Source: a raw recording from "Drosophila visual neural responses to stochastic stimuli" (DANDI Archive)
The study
The authors altered ion channel expression in single cell types of the fly motion-detection circuit and asked how the timing of excitatory and inhibitory inputs to the direction-selective T4 and T5 cells relates to their speed tuning.

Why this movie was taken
It is one of many recordings made to compare visual responses of circuit neurons with and without channel manipulations. It shows the optic lobe of a living female Drosophila under two-photon excitation (930 nm). Tm3 neurons, excitatory medulla inputs to T4, carry GCaMP6f (brighter when calcium rises) and express the bacterial sodium channel NaChBac. There is one greyscale fluorescence panel. The session used visual stimuli, but what was shown during this clip, and when, is not stored. The clip is an excerpt (raw frames 4345-5124 of 11577), 4 frames averaged into each, 195 frames over 0-59.69 s (about 0.31 s each). Times assume 13 Hz; the file's series header says 3 Hz, taken to be an error. Frames appear already motion-corrected, which can leave black margins and jumps; light smoothing, fixed contrast, 2x enlargement. Horizontal stripes or uniform flicker are probably stray stimulus light. Scale is not recorded; orientation may be rotated or mirrored.

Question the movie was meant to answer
How does calcium in Tm3 neurons expressing NaChBac vary over time and across the field during a visual stimulation session?

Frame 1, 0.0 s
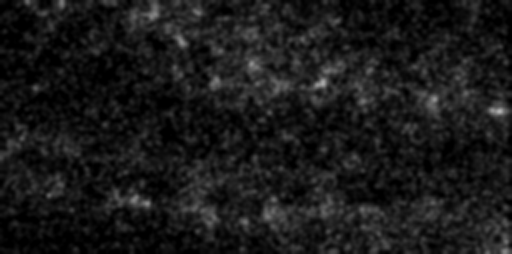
Tm3 neurons are columnar relay cells, repeated across the medulla so that each samples a small patch of visual space. From other work, photoreceptors drive L1, whose glutamate can inhibit Tm3 through the chloride channel GluClα. When light increases, L1 hyperpolarizes, Tm3 depolarizes and admits calcium, and it excites T4 dendrites in medulla layer M10 with acetylcholine. L1 is not the only route: Tm3 ON responses also draw on GABA receptors, and survive loss of GluClα from single cell types (PMC6845231). NaChBac, a voltage-gated sodium channel that inactivates slowly, often produces depolarizing plateaus longer than 100 ms, but in some fly neurons it lowers excitability instead (PMC12487611). The experiment asks how it reshapes the timing of excitation reaching T4; GCaMP6f reports only the resulting calcium, smoothed by the indicator's own kinetics.

At this moment most Tm3 processes appear to hold little calcium. Weak signal lies in two broad bands separated by a dimmer zone crossed by thin neurites, consistent with input arbors (M1 and M5) in one band and output arbors (M9/M10) in the other, although this frame does not tell which is which. Compact patches within the bands are therefore called sites here: they could be dendritic clusters or synaptic terminals. They may be active or simply express more indicator; one noisy frame cannot separate these. No synchronous, field-wide activation is evident.

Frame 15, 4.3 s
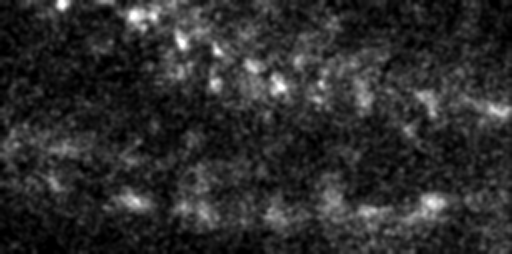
Many Tm3 neurons are now admitting calcium, so the population has left its quiet state. Their processes stay dim until about 1.8 s. At 2.2 s the columns toward one end (the near end) lead, their upper sites almost doubling in one step, and a lower-layer site near the opposite end starts with them. The central sites in both layers follow one step later, sag near 3.4 s and are strongest at 4.3 s, while the near-end columns stay raised throughout. Both arbor layers gain signal, as expected if depolarization spreads through each cell and opens calcium channels throughout its arbors. The patches brighten in place while the zone between the bands stays dark, which favours activity over stray light.

The columns are not in lockstep: near-end cells switch on and hold, while central ones fluctuate. Each column probably follows the contrast in its own part of visual space, so the near end may see steady or repeated light increments and the centre a more variable pattern. NaChBac-supported depolarizations summing in the slow indicator could contribute; this interval alone does not separate them.

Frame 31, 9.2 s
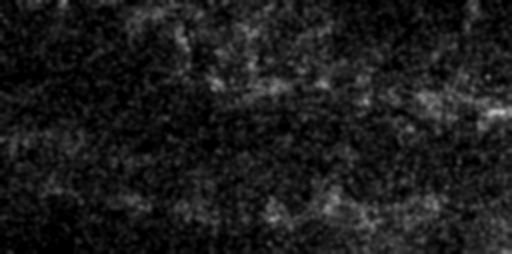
Tm3 neurons in the near-end columns end a raised period of about five seconds, and the central columns take over briefly before the field falls quiet. Calcium keeps building after 4.3 s and peaks at 5.2-5.5 s in most sites. Central sites sag at 5.8-6.5 s while near-end ones stay raised. Around 7.1-7.4 s the near-end columns drop toward rest in both layers, and the opposite-end lower site falls with them. Central and opposite-end upper sites, with central lower ones, instead climb to a second peak at 7.7 s, decline over the next second and are faint by 8.9-9.2 s. That handover argues against stray light or focus as the cause.

Five seconds outlasts GCaMP6f's decay, so the near-end cells probably received sustained or repeated drive that ended as L1 inhibition returned. A light increment in the central columns at about that moment would explain their late peak. NaChBac has not locked these cells into a lasting plateau, but plateaus of a few hundred milliseconds would be hidden at this frame rate. The opposite-end upper and lower sites follow different courses, so patches facing each other across the gap need not belong to the same cell.

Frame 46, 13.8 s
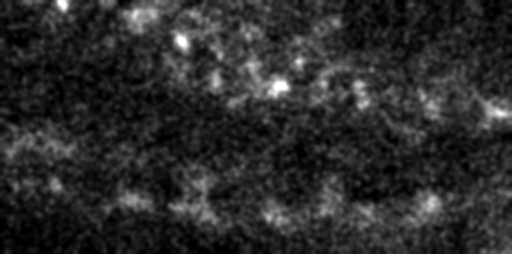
Tm3 neurons rest for about three seconds, then the near-end columns start a second raised period and the central ones join about 1.5 s later. Apart from a modest, brief rise in a central lower-layer site at 9.8 s, both layers stay faint until near-end sites begin to fill at 12.0 s, about ten seconds after their first onset. By 12.9 s near-end upper and lower sites and the opposite-end lower site have risen while central ones are still at rest; by 13.8 s activity spans the field, strongest in a few compact upper-layer sites.

The same near-end columns leading again suggests that a repeating stimulus, rather than chance firing, sets the start, though two onsets cannot prove a rhythm. The central columns' delay would fit a different contrast in their part of visual space, or a higher threshold. The strongest central sites were already faintly visible at rest, so they are probably fixed structures refilling with calcium. They jump within one step, which NaChBac's regenerative current could sharpen, but a strong shared stimulus would do the same. The quiet before it shows that these cells can rest for seconds despite the added channel.

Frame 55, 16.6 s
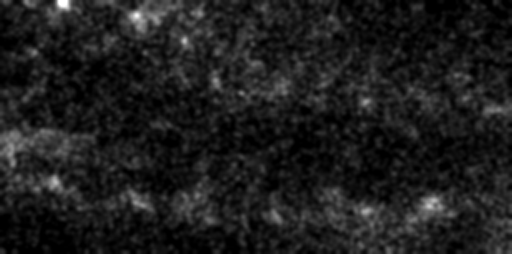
Central Tm3 neurons drop out first, while the near-end columns keep calcium raised, as in the earlier raised period. The brightest central upper-layer site loses much of its signal by 14.2 s and fades further by 15.4 s, with a small recovery at 15.7-16.0 s. Near-end upper sites stay strong until about 16.0 s, and lower processes there are still active at 16.6 s. Calcium entry therefore probably stopped early in the central cells, as inhibition returned, and extrusion cleared what remained. No NaChBac plateau lasting seconds holds those cells up, although a shorter one would not be resolved.

The opposite-end lower site behaves like the near-end columns: it stays raised and brightens most at 15.7 s, when near-end and central lower sites also gain and central upper ones recover slightly. The mismatch with the upper layer is therefore probably one of columns rather than layers, with this site belonging to cells whose other arbors lie elsewhere.

By 16.3-16.6 s opposite-end upper sites fall slightly below their level in the preceding lull. That would fit a graded cell pushed below its resting calcium by local darkening or surround inhibition, though noise or a small focus shift could contribute.

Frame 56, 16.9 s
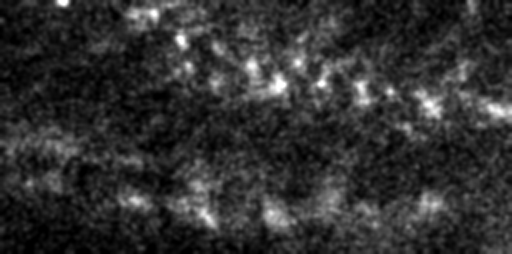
Tm3 neurons in the central columns and the upper sites toward the opposite end fire up together, with calcium climbing steeply within a single 0.3 s step. A row of spaced, compact upper-layer sites goes from barely above background to strongly bright, about 2.5 to 3.5 times its previous level. Several, including the central one that faded after 13.8 s, brighten where faint signal already lay, so these are probably fixed structures in neighbouring columns.

Such near-simultaneous recruitment, unlike the staggered start of this period, suggests a light increment shared by many columns, withdrawing L1 inhibition from all of them at once. It comes about five seconds after the near-end onset, the same delay as the central peak at 7.7 s, so it may mark the end of a stimulus episode. NaChBac could steepen the rise, but GCaMP6f alone can follow a normal response this fast.

Central lower-layer sites gain by a similar factor, so the whole arbor is probably depolarized. Near-end upper sites do not change and lower processes there ease slightly; those columns probably see different contrast. This uneven response argues against stray light.

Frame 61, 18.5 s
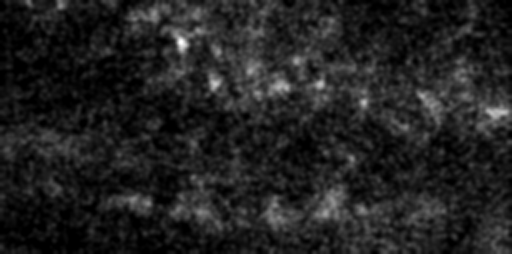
Tm3 neurons complete this shared response and return toward rest within about 1.5 s. Calcium climbs for one more step, peaking at 17.2 s in the central upper-layer sites and in a central lower-layer site. At that same moment the near-end columns lose their calcium, their upper sites dropping at 17.2-17.5 s and lower ones reaching rest by 17.8 s, so a second five-second raised period ends as the centre peaks, as around 7 s. The upper row loses much of its signal by 17.5 s, changes little through 17.8 s, then declines to faint spots by 18.5 s. In the central columns the two layers rise and fall together, so they probably share a drive.

Probably the stimulus changed once for the whole field: near-end columns lost their drive while central ones saw a brief light increment, whose end or adaptation let extrusion empty them. The brief hesitation may reflect residual entry, a weak second input or noise. NaChBac could stretch this tail, but it does not hold the population depolarized for seconds.

Recovery is uneven: one upper site toward the centre from the near end stays bright through 18.5 s, and the outermost opposite site also retains signal. Those cells may still receive drive, or carry more indicator.

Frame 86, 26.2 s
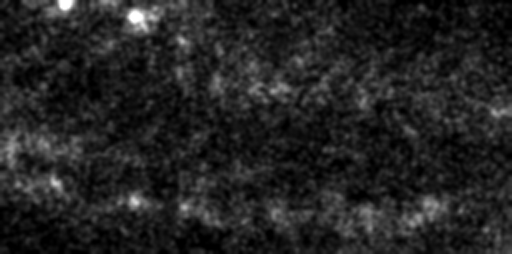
Tm3 neurons empty almost fully of calcium, then the near-end columns begin a third raised period, again about ten seconds after the last. The upper site that outlasted the previous response is faint by 19.7 s, and by 20.9 s the lower layer is almost dark. Near-end upper sites start to fill at 21.5-21.8 s and the lower processes follow. Central sites gain only modestly and most at 23.4-23.7 s, when the opposite-end lower site, which again keeps time with the near end, is brightest. Central sites are back near rest by 24.3 s, while the near-end columns stay raised to 26.2 s.

Three onsets at near-regular intervals point to a repeating visual stimulus. Light at the near end probably stayed high or rose repeatedly, keeping L1 inhibition low; NaChBac could support such a long depolarization, but need not.

Opposite-end upper sites fall clearly below their lull level for most of 24.3-26.2 s while near-end ones are at their brightest. Those cells may be darkened or inhibited by their surround, which would lower calcium they hold at rest. The outermost opposite site, visible in the lull, dims too, so its resting signal probably includes some calcium.

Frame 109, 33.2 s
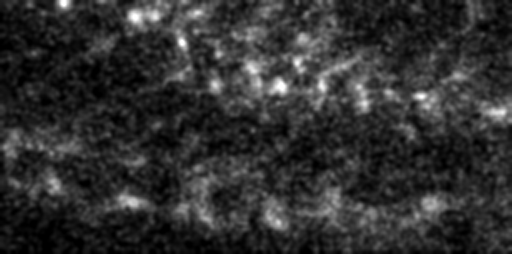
Tm3 neurons in the central columns fire together as the near-end period closes, subside for several seconds, then activity returns across nearly the whole field. At 26.5 s central sites in both layers roughly double in one step while near-end ones are still bright. From 26.8 to 27.4 s the near-end columns lose their calcium, and the central ones stay raised to 27.7 s. This is the third time the centre has peaked as a near-end period of about five seconds ends, so one stimulus change probably removes drive at one end and provides a light increment in the middle.

Central calcium falls mostly by 28.3 s, lingers weakly and is near rest by 30.5 s. Near-end sites stir slightly from 31.1 s and rise clearly at 32.0-32.3 s, ten seconds after their previous onset, and by 33.2 s both layers and both ends are active. This time the centre joins almost at once, so the increment was probably shared more widely. The same central sites refill as before, supporting fixed structures. Thin oblique neurites also become visible, perhaps because calcium rises along them; the tissue moved between 30 and 32 s, so focus could contribute.

The outermost opposite site stays bright through the lull, favouring higher indicator or resting calcium.

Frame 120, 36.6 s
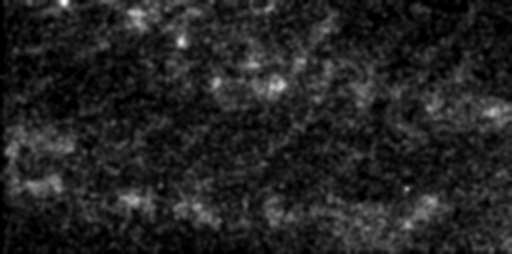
Tm3 neurons across most columns hold calcium high for nearly three seconds, the longest field-wide response so far, then let it collapse. Central upper sites strengthen by 33.8 s, dip sharply at 34.8 s, and climb again within one step to a peak at 35.1-35.4 s, when central and opposite-end lower sites are also brightest. Both layers weaken from 36.0 s and are much dimmer at 36.6 s.

The dip and shared rebound suggest two closely spaced drives, probably light increments that lifted L1 inhibition twice before calcium had cleared, rather than one flat plateau. Near-end columns dip much less and stay raised throughout, so the two increments were probably strongest for the centre. NaChBac could help bridge them, but stimulus timing and matched control cells would be needed to show it.

Extrusion probably explains the fall, in which the oblique neurites fade with the sites they join; a small focus change cannot be excluded. Near-end lower processes outlast the centre, still active at 36.6 s, so those cells may still be driven. The outermost opposite site brightens most near 35-36 s and dims at the end, so it is responsive too, whatever its resting signal.

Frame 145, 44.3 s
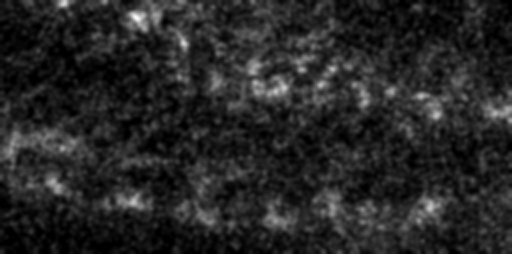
Tm3 neurons in the central columns fire again as the near-end period ends, rest, then calcium rebuilds more slowly across most of the field. The near-end processes drop at 36.9-37.2 s, about five seconds after they rose, while central upper and lower sites climb to a peak at 37.5-37.8 s. This is the fourth such handover, probably one stimulus change that withdraws drive from the near end and briefly lifts L1 inhibition centrally. The upper row falls first, by 38.2 s, whereas lower sites brighten again at 38.5 s and linger to 39.1-39.4 s before both layers are faint at 40.0-40.6 s. No NaChBac plateau lasting seconds appears.

From 41.8 to 44.0 s calcium climbs in steps as the near-end columns begin another raised period, ten seconds after the last, and central sites join from about 42.8 s. The main central upper site refills less than at 37.8 s, while neighbouring sites become comparably bright. Its calcium is therefore graded, though summed or desynchronized regenerative events could also produce this. The finer clusters seen at 44.3 s may partly reflect a focus change.

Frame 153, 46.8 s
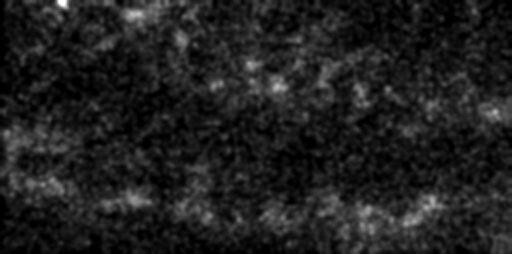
Tm3 neurons in the central columns let the previous wave subside, then admit a short, sharp pulse of calcium, while the near-end columns stay in their raised period. Central upper sites weaken by 44.6 s, recover partly by 45.2 s and jump together at 45.5 s, when central lower sites also gain. Most of the upper signal is lost one step later and little remains by 46.5 s. A brief local light increment probably lifted L1 inhibition, and its return stopped calcium entry. NaChBac may sharpen the rise, but the rapid fall again leaves no sign of a long plateau here.

Near-end lower processes dim as the centre peaks and recover by 46.2 s, so those columns probably receive different drive. Near-end upper sites outlast the central pulse and are brightest at 46.2 s, showing that response duration also varies across the field.

Opposite-end upper sites sink below their lull level at 46.2-46.5 s, perhaps darkened or inhibited by their surround, although the tissue moved slightly at 46.5 s. The slight regain at 46.8 s may start another response, but noise or recovery from that movement could explain it.

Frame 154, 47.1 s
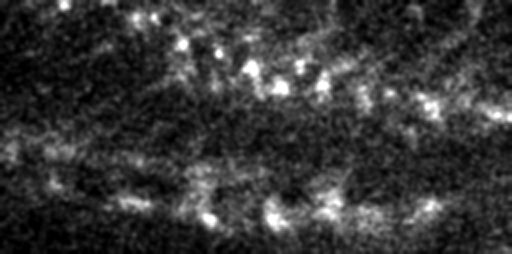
Tm3 neurons from the centre to the opposite end fire together, with calcium climbing two- to threefold in both layers within one 0.3 s step. The row of spaced upper sites fills where faint signal already lay, and several central lower sites brighten with it, so a light increment shared by many columns probably lifted L1 inhibition at once. It comes about ten seconds after the previous handover and about five into the current near-end period, where such shared responses have come before.

These central cells respond strongly again only about 1.6 s after their last pulse. NaChBac inactivates slowly in other work; here it has either recovered enough by then or is not needed for the rise.

The near-end columns do not oppose the rise: their upper sites and part of their lower processes brighten slightly while the rest hold steady, so for this one step the response spans almost the whole field. The step is nevertheless far larger in the centre, and the zone between the layers stays dark, which argues against stray light. Crisper clusters and newly visible oblique neurites could partly reflect recovery from the small movement just before.

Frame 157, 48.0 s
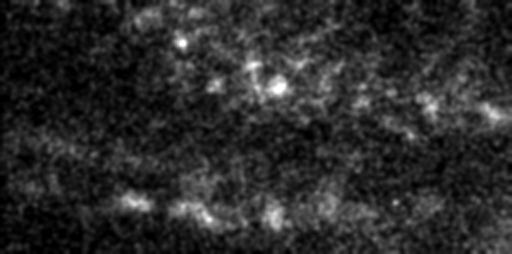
Tm3 neurons begin to end this shared response column by column, without any further field-wide calcium entry. The near-end columns go first: their upper sites and lower processes drop by 47.4 s, closing a raised period of about five seconds, and the opposite-end lower site falls with them. Most central lower sites stay bright until 47.7 s and ease at 48.0 s. In the upper row, one central site stays strongly bright throughout, while a neighbour toward the opposite end has lost nearly half its signal by 48.0 s.

The near-end columns probably lost their drive when the shared increment came, and central inhibition returned later and at different times across visual space, with extrusion then clearing each site. Neighbouring cells could also differ in NaChBac level or clearance, so the persistent site may be a longer response, but a tail under one second is also within GCaMP6f's own decay.

A lower site between the centre and near end brightens to 47.7 s while the near-end processes fade, so the decline is not uniform. This argues against a simple loss of focus, although a rounded structure appearing beyond the lower layer at the opposite end shows that the imaged plane is shifting slightly.

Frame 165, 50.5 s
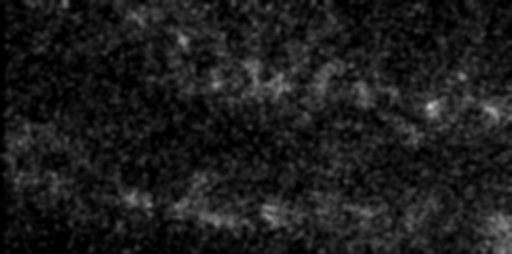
Tm3 neurons let the shared response collapse and settle near rest, with only modest local calcium entry afterwards and none in the near-end columns. The persistent central upper site loses about half its signal within one step, by 48.3 s, and stays weak, so its tail was brief and gives no sign of a lasting NaChBac plateau. L1 inhibition has probably returned across most columns, with extrusion clearing the sites. Nearly every site dips at 48.3 s and partly rebounds at 48.6-48.9 s, when the tissue had just moved, so focus exaggerates this synchronous fall.

The lower layer partly recovers: the site between the centre and near end strengthens through 49.5 s, then fades by 50.5 s, with weaker gains in neighbouring lower sites, while central upper sites stay low. That could be a weak, local light increment in cells sampled mainly in the lower layer, or a lower plane cutting more of their arbors. It is graded and small, so NaChBac does not force every response to full size.

At 50.5 s one upper site toward the opposite end stands out mainly because others have dimmed; it is hardly brighter than before, so it does not establish a new response.

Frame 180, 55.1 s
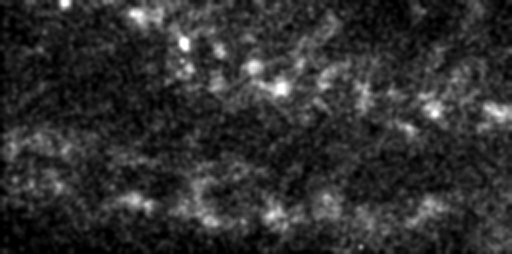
Tm3 neurons in the near-end columns start another raised period, ten seconds after the last, and the rest of the field joins them strongly about three seconds later. Both layers are close to rest at 51.1 s. A brief, modest rise crosses much of the field at 52.0 s, and by 52.9 s near-end upper sites and lower processes have filled with calcium while central ones gain only slightly. The near-end sites stay raised through 53.5-54.2 s as the centre and opposite end empty, probably because light increments kept L1 inhibition lower there.

By 55.1 s central and opposite-end upper sites have jumped and central lower ones have refilled, suggesting a shared increment. Near-end lower processes barely change, so the rise is not uniform, although the crisper clusters may partly reflect focus. The same sites thus give small and large responses within seconds, so NaChBac does not impose one fixed size.

Opposite-end upper sites, including the outermost one, are below their lull level at 54.2 s. This suggests that what they hold at rest is partly calcium, withdrawn when those columns are inhibited, although the tissue moved slightly in that frame.

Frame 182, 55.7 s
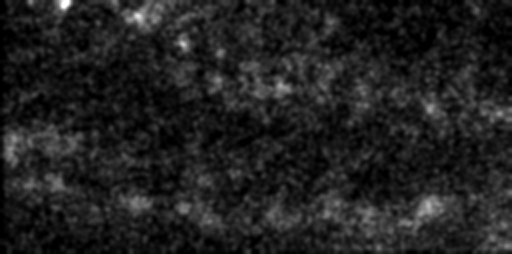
Tm3 neurons in the central and opposite-end columns end the shared response within about 0.6 s, in two stages, while the near-end columns remain in their raised period. By 55.4 s most central lower sites, several upper ones and the outermost opposite upper site have already dimmed, while the main central upper site and a compact one toward the near end still hold calcium. By 55.7 s these two have also lost most of theirs.

L1 inhibition probably returned across most columns, calcium entry stopped and extrusion followed. The lag at the brightest sites may reflect a larger calcium load or indicator decay rather than NaChBac-prolonged depolarization, and no lasting plateau follows.

The outermost near-end upper site stays bright, and lower processes there persist, so those columns are probably still driven. The opposite-end lower site, which has kept time with the near end, refills at 55.7 s, probably from that same drive. This unevenness argues against focus loss alone, although the tissue moved slightly at 55.4 s, which may exaggerate the broad dimming and help explain the neurites' disappearance.

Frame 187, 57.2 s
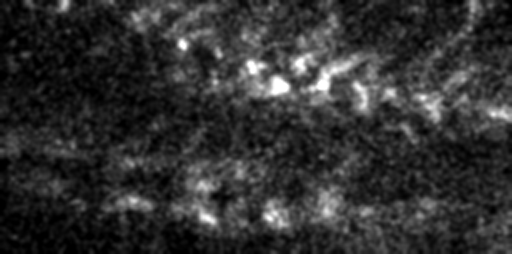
Tm3 neurons in the central columns respond twice in quick succession, the second time far more strongly, just as the near-end raised period ends. Calcium builds moderately in both layers by 56.3 s and falls back at 56.6 s. Two neighbouring central upper sites then jump at 56.9 s, and by 57.2 s the row from the centre to the opposite end is strongly filled, with several central lower sites bright too. Probably a weak, then a stronger light increment lifted L1 inhibition; the one-step lead could reflect stimulus position or a lower threshold. NaChBac may steepen this rise, but the smaller first response again shows graded calcium.

Near-end upper sites keep their calcium through the dip, then fall as the centre peaks, and lower processes there dim too. This handover, about five seconds after the near-end onset and ten after the previous one, matches the earlier cycles, so a scheduled stimulus change is a better explanation than spontaneous firing. It also argues against stray light. The oblique neurites vanish and return with the central signal, so calcium may rise along them, although small focus shifts could exaggerate both dip and rebound.

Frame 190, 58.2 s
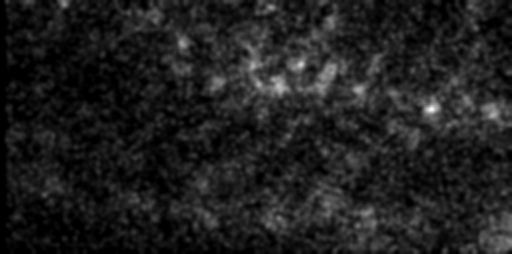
Tm3 neurons from the centre to the opposite end wind down this strong response over about a second, with no further field-wide calcium entry, while the near-end columns are already reaching rest. The central upper row starts to weaken by 57.5 s, most clearly along the oblique neurites and flanking sites, while the main central site stays bright until 57.8 s and then loses about a third of its signal by 58.2 s. Central lower sites fall through 57.8-58.2 s, the last of them close to rest by then. Probably L1 inhibition returned across most columns, calcium entry stopped and extrusion took over. A tail this short needs no NaChBac plateau, since GCaMP6f decay and a larger calcium load could account for it.

One compact opposite-end upper site peaks a step later than the centre and remains the brightest site at 58.2 s, so that cell may still be driven or clear calcium more slowly. The tissue moved at 57.8-58.2 s, and the rounded structure beyond the lower layer at the opposite end, present since about 48 s, brightens further, so a focus shift probably exaggerates the final dimming.

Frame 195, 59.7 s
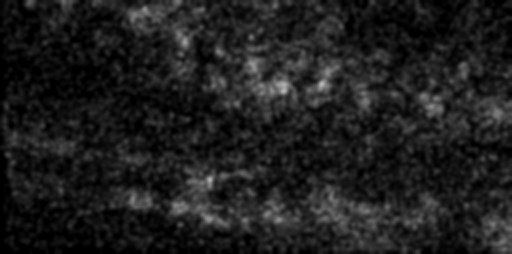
Tm3 neurons stay near rest across the field, with only a small calcium rise in some lower-layer sites just before the clip ends. The compact opposite-end upper site loses most of its calcium by 58.8 s, so its persistence at 58.2 s was only a short tail. Lower-layer sites stay faint through 59.1 s; those between the centre and near end then brighten within one step at 59.4 s and part of the gain is lost by 59.7 s. Central upper sites barely change, and the near-end lower processes that lead each raised period remain at rest.

This is therefore probably not a new near-end response, which on the rhythm seen so far would not yet be due. It resembles the weak lower-layer stirring at 49.5 s, in the corresponding lull. A small local light increment, spontaneous activity or recovery of focus after the movement at 57.8-58.5 s could each explain it. If it is activity, it is small, so NaChBac again does not force full-size output. The clip ends before its course can be followed.

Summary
Tm3 neurons are columnar medulla cells that, in other work, depolarize when light increases, as L1's glutamatergic inhibition and GABA pathways allow (PMC6845231), and then excite T4. Here their calcium, reported by GCaMP6f, follows a ten-second cycle, seen six times. Near-end columns, in both layers, rise at about 2, 12, 22, 32, 42 and 52 s, stay raised for about five seconds, fall at about 7, 17, 27, 37, 47.5 and 57 s and then rest. A lower-layer site near the opposite end keeps the same time. Central columns and opposite-end upper sites fluctuate during each raised period, then peak as it ends (7.7, 17.2, 26.5-27.7, 37.8, 47.1 and 57.2 s) and decay over one to two seconds. They also gave extra responses within periods (13.8, 45.5, 55.1 s), the longest at 33.2-36.0 s. The small lower-layer rise at 59.4 s falls in a lull. The same sites refilled each time; whether they are dendrites or terminals is not shown.

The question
Calcium in these NaChBac-expressing cells is largely periodic in time and divides the field into two groups of columns. A ten-second rhythm accounts for over 80% of the near-end variance but only about 30% of the central variance, where responses are more variable and graded. A second NaChBac fly, recorded over the same frames of its session, switches on and off at nearly the same times, so the rhythm is almost certainly the stimulus schedule: about five seconds of one stimulus, then five of another condition. A control fly without the channel also shows a ten-second rhythm, so NaChBac is not needed for it. Which faster events were visual is unknown. No plateau outlasts these periods, but NaChBac plateaus elsewhere are often only somewhat longer than 100 ms (PMC12487611) and would be hidden here. One control fly, without stimulus content, cannot show what NaChBac changed. The tissue moved at about 30-32, 46-48, 50-51, 54-55 and 58 s, and the plane changed slightly near 47.5 s.

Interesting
1. Central columns peak when near-end ones switch off. Overall the two groups are not opposed; their fast fluctuations are almost uncorrelated. The change between conditions may be a light increment for the centre and loss of drive for the near end, or surround inhibition may lift. I am confident of the timing, unsure of the cause. Receptive-field mapping and uniform flashes would separate these.

2. Opposite-end upper sites sometimes fall below their lull level during near-end periods (24.3-26.2, 46.2-46.5, 54.2 s). Resting Tm3 cells may hold calcium that darkening or inhibition removes. Confidence is low to moderate, because signal is weak and tissue moved in the later two. Dark flashes with a calcium-independent red marker would test it.

3. Central sites give small and large responses within a second (56.3, 57.2 s), and strong ones about 1.6 s apart (45.5, 47.1 s), and their upper and lower layers usually agree. Output looks graded and quickly repeatable despite NaChBac, but regenerative events could sum in the indicator and a site may hold several cells. Voltage recording during contrast steps, with matched controls, would test this.

